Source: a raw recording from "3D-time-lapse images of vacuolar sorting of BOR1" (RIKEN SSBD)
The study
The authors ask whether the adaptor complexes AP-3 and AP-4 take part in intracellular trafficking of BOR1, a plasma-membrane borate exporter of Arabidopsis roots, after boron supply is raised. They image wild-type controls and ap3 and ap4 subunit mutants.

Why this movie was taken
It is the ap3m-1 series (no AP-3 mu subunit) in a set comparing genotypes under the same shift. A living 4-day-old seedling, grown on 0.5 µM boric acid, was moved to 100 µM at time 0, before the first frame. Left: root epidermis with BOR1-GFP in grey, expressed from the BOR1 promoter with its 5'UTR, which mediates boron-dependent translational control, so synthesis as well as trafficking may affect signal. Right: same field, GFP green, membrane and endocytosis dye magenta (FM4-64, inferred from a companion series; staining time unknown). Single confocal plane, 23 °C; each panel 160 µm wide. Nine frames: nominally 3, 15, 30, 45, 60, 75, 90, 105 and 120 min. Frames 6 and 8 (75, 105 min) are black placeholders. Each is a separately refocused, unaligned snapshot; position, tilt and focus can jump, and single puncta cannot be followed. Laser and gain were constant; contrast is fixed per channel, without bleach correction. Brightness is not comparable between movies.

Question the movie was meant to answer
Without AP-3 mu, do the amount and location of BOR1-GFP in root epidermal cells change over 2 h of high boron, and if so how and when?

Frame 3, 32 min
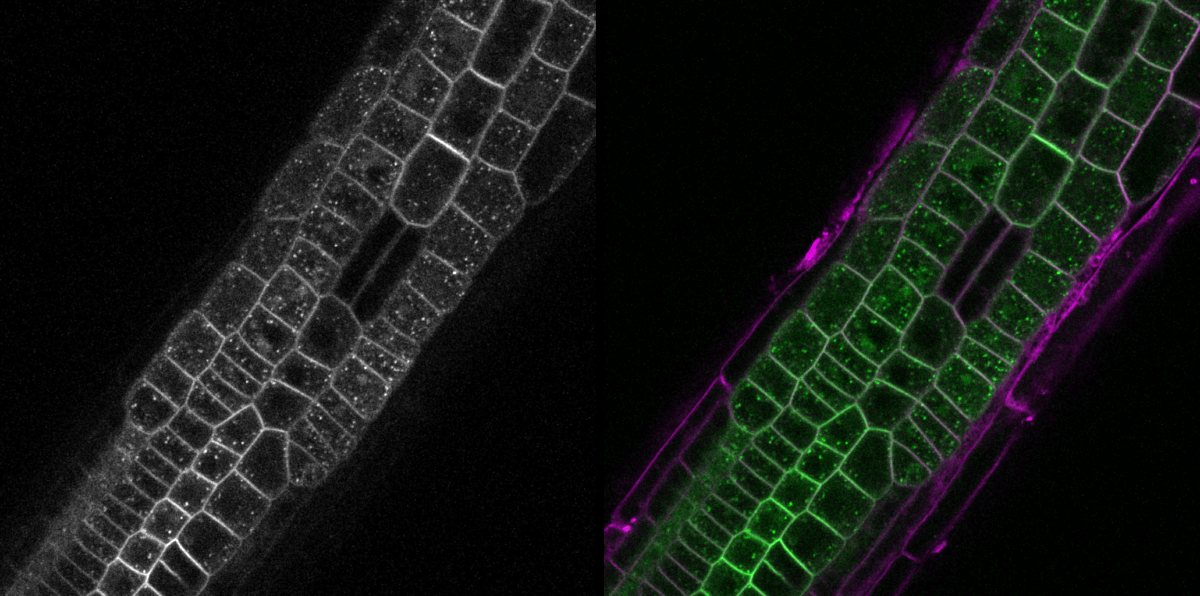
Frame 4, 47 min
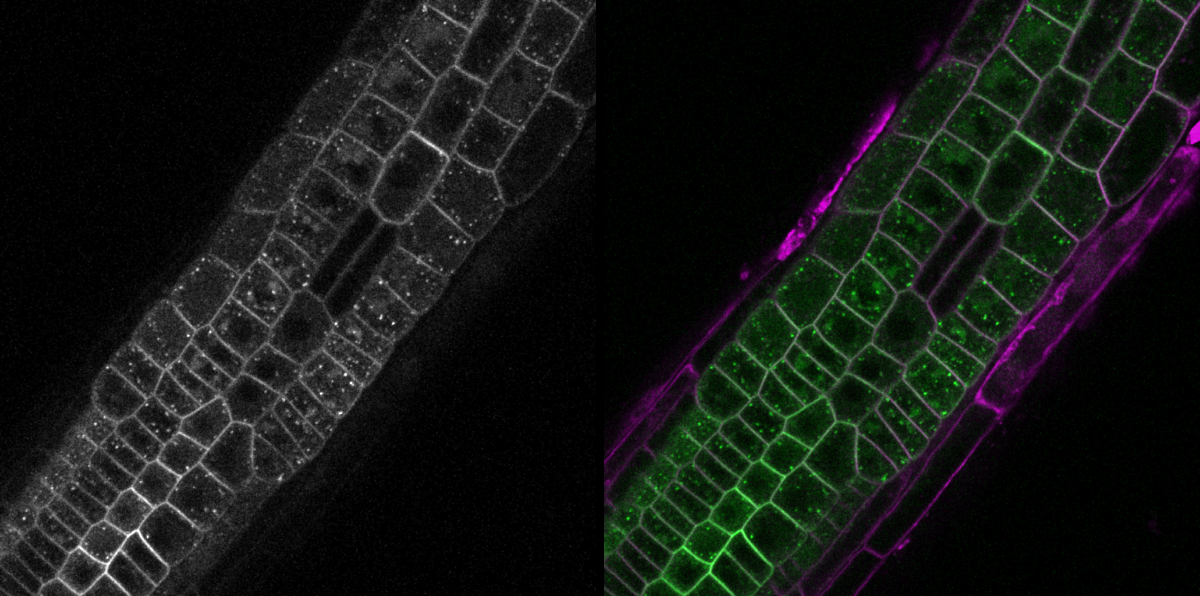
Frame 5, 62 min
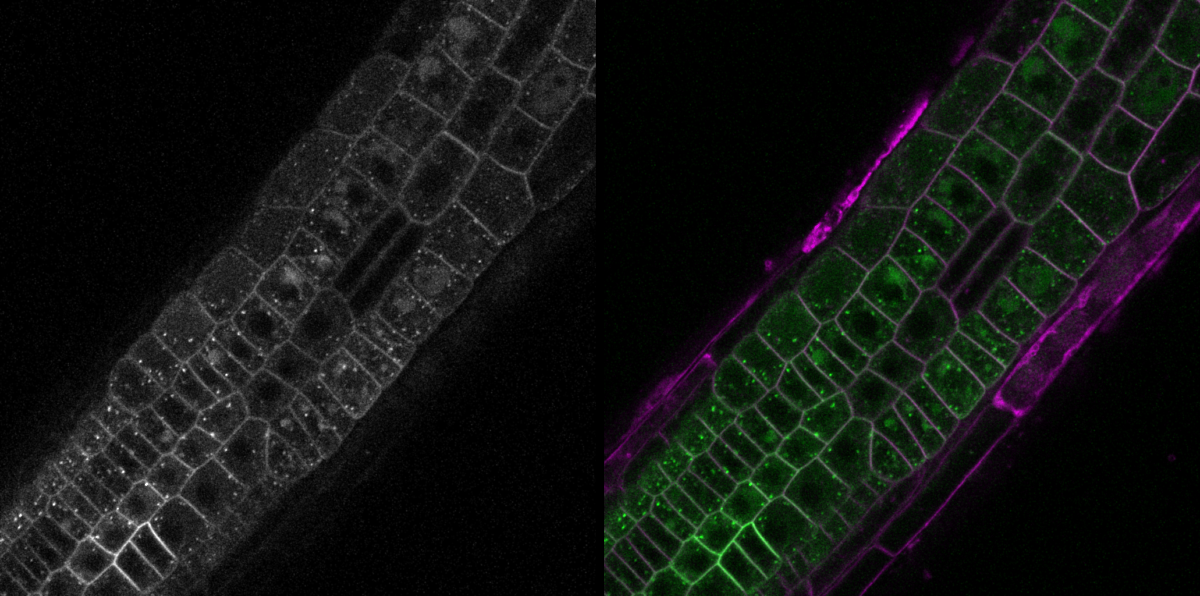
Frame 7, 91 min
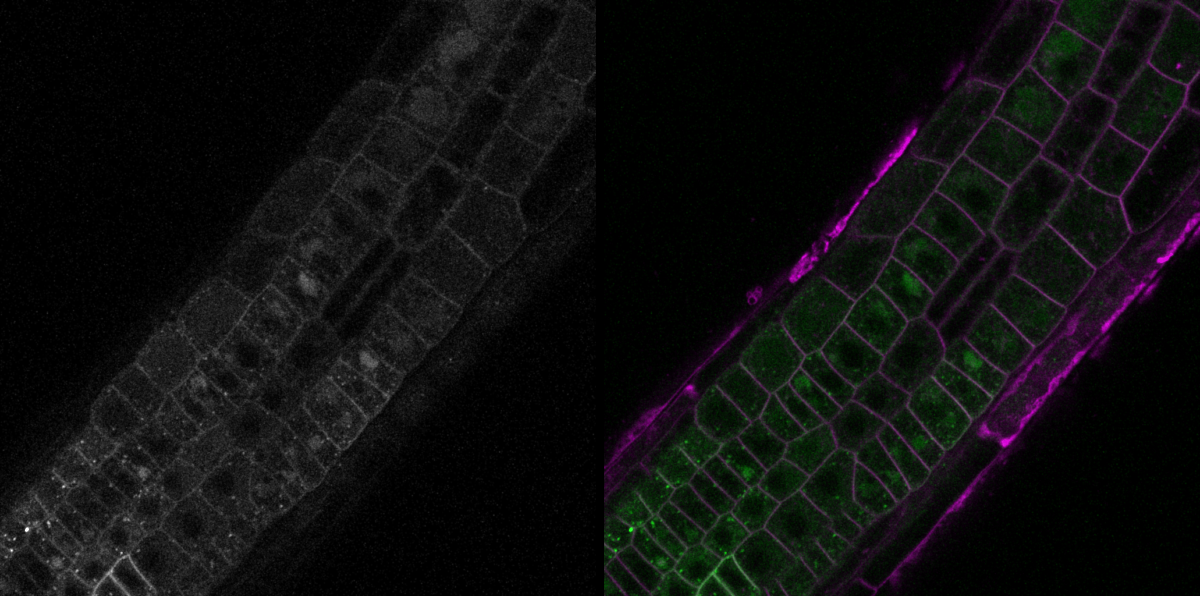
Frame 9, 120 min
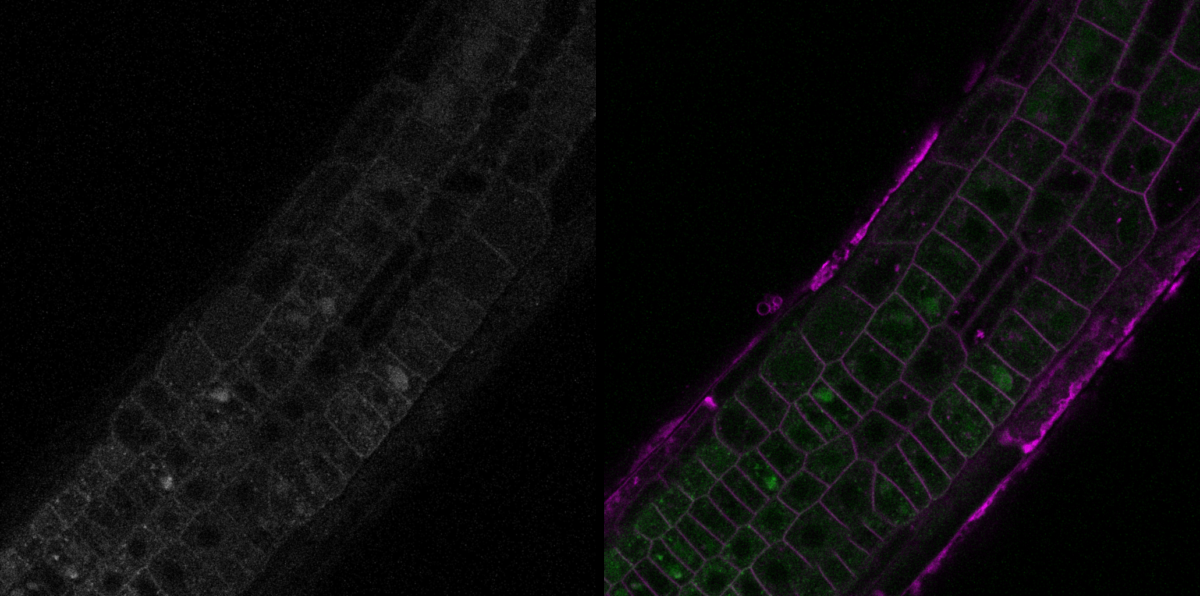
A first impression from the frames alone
BOR1-GFP lingers in broad lobed bodies after the membrane and puncta have emptied. The frames show diffuse or lobed GFP regions emerging at 45 min, clearest at 60 and 90 min, and still faint at 120 min, when plasma membrane and puncta are almost gone. According to the notes, wild-type roots lose surface and punctate signal on the same schedule without these bodies. It is known that AP-3 mutants have misshapen vacuoles and poor vacuolar protein breakdown. My inference is that uptake is normal, but GFP is digested or quenched too slowly in the vacuole. A vacuole identity is not shown, and only one mutant root is seen.

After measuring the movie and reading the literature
Boron transporter lingers inside some adaptor-mutant root cells
In one root lacking the AP-3 mu subunit, a fluorescent boron transporter left the cell surface about as fast as in two wild-type roots, but roughly one cell in ten then showed a glowing internal body, about 3 to 8 micrometres across, of a kind not seen by eye in those wild-type roots.

The decisive tests are missing: no tonoplast marker, no pH or protease test, no second ap3m-1 root and no rescue. The one available compartment test, exclusion of the membrane dye, did not support a clean vacuolar lumen: dye was raised in 19 of 19 bodies. What follows is therefore an observation in one root with an inferred cause.

When boron becomes plentiful, Arabidopsis root cells withdraw BOR1 from the surface and send it through multivesicular bodies to the vacuole (established). In this ap3m-1 root the early steps look ordinary. Surface BOR1-GFP at 120 min is 13% of its starting value, against 12% and 14% in two wild-type roots and 24% and 32% in two AP-4 mutant roots. Punctate area rises and falls much as in wild type.

What differs comes later. From about 45 min, and clearly at 62-120 min, some cells hold a diffuse, lobed body, often beside the nucleus. I measured 8, 6 and 5 at 62, 91 and 120 min, in roughly 72, 66 and 62 segmented cells, so about one cell in ten. They cover 6-45 square micrometres at 2-4 times local brightness. By eye, unblinded, none of four other roots shows them.

Automatic counts alone do not prove this. The detector finds 10, 7 and 7 hits in ap3m-1, but also 7 in one wild type at 120 min and up to 10 in AP-4 mutants, where hits lie mainly on edges and walls. Two cruder segmentations scored wild type higher at 120 min. Pasted bodies at +2x were mostly recovered in every root, but at +1x only 20-63%, so faint wild-type bodies are not excluded. Of four cells followed because they had a body at 91 min, three are still strong at 120 min and one fades. First appearance is judged by eye, since the same measure is high at 18 min.

These are single-plane snapshots, lightly smoothed, shrunk and shown with gamma; there is no projection or averaging over time. Smoothing could not create bodies 3-8 micrometres wide, but refocusing and plane choice can change how many are seen, and 75 and 105 min are missing.

Slow removal or quenching of GFP in a vacuole or its precursor is the best reading (about 50%). Unfused late endosomes and seedling or light-history variation remain live. One of 12 viewed bodies overlaps a dye ring, but dye follows GFP even at 18 min, so bleed-through is possible.

The nearest paper opened, on AP-3 mu mutants, cites AP-3 as needed for vacuole function (PMC3871816). What may be new is BOR1 as cargo and the order of events. The source paper was not found, and its Figure 3D may already show this.

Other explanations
1. Clustered or enlarged late endosomes that do not fuse with the vacuole (about 25%). For: dye raised in 19 of 19 bodies, one ring, nearby puncta. Against: diffuse texture, areas up to 45 um2, whole-volume dim fill in shootward cells.
2. Seedling-to-seedling or light-history variation in vacuolar GFP, not caused by AP-3 (about 17%). For: 1 mutant root, about one cell in ten affected; a paper I opened says vacuolar lumen proteins seem to be degraded faster in light than in dark (PMC4844315). Against: 0 of 4 other roots, but their light history is unknown.
3. Autofluorescence or stressed cells (about 4%). Against: appears after internalisation and fades in 1 of 4 followed cells.
4. Focus, display or processing artefact (about 2%). Against: 3 of 4 followed cells show a strong body at two or more times; fixed contrast; wild-type planes also cut through nuclei. Plane choice could still change how many bodies are seen.
5. New BOR1-GFP held in ER or Golgi (about 2%). Against: boron represses synthesis through the 5'UTR (established, cited).

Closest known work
Nearest paper opened: PMC3871816 (passages). It studies Arabidopsis AP-3 mu mutants and cites Feraru 2010 and Zwiewka 2011 for AP-3 in vacuole biogenesis and function. Differs: its subject is ABA response, with no BOR1 in the passages read. Left as possibly new: BOR1 as cargo, a two-hour course, and normal surface loss followed by persistent internal bodies.
Feraru 2010 (PMC2947184, could not open) and Zwiewka 2011 (PMC3357998, could not open): AP-3 and lytic-vacuole function, known here from titles and that citation. They could contain a similar cargo result.
PMC8136889 (passages): high boron sends ubiquitinated BOR1 through MVBs to the vacuole. Same cargo and route; no AP-3 in passages read.
PMC4737877 (passages): BOR1-GFP-HPT disappears after 3 h at 100 uM boron; similar assay, no AP-3 seen.
PMC3954168 (passages): borate-induced BOR1-GFP endocytosis in tobacco cells; no AP-3 seen.
PMC7997971 (passages): AP-4 in the vacuolar-trafficking zone of the TGN; no BOR1 seen.
PMC4844315 (passages): light and vacuolar protein breakdown, used for a rival.

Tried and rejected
Opening-ratio and cell-interior segmentations: membranes dominated, and both favoured Figure3D_WT over ap3m-1 at 120 min. Detector count as a genotype test: rejected, because AP-4 mutants and Figure3D_WT at 120 min score as many hits; used only with inspection of hit positions. Crowded injections (8-50% recovery): replaced by single injections. Dye as a compartment test: uninformative. Raw opened maximum in followed cells: not usable to date first appearance. A check failed and was rerun as a check. All ten searches used; source paper not found.

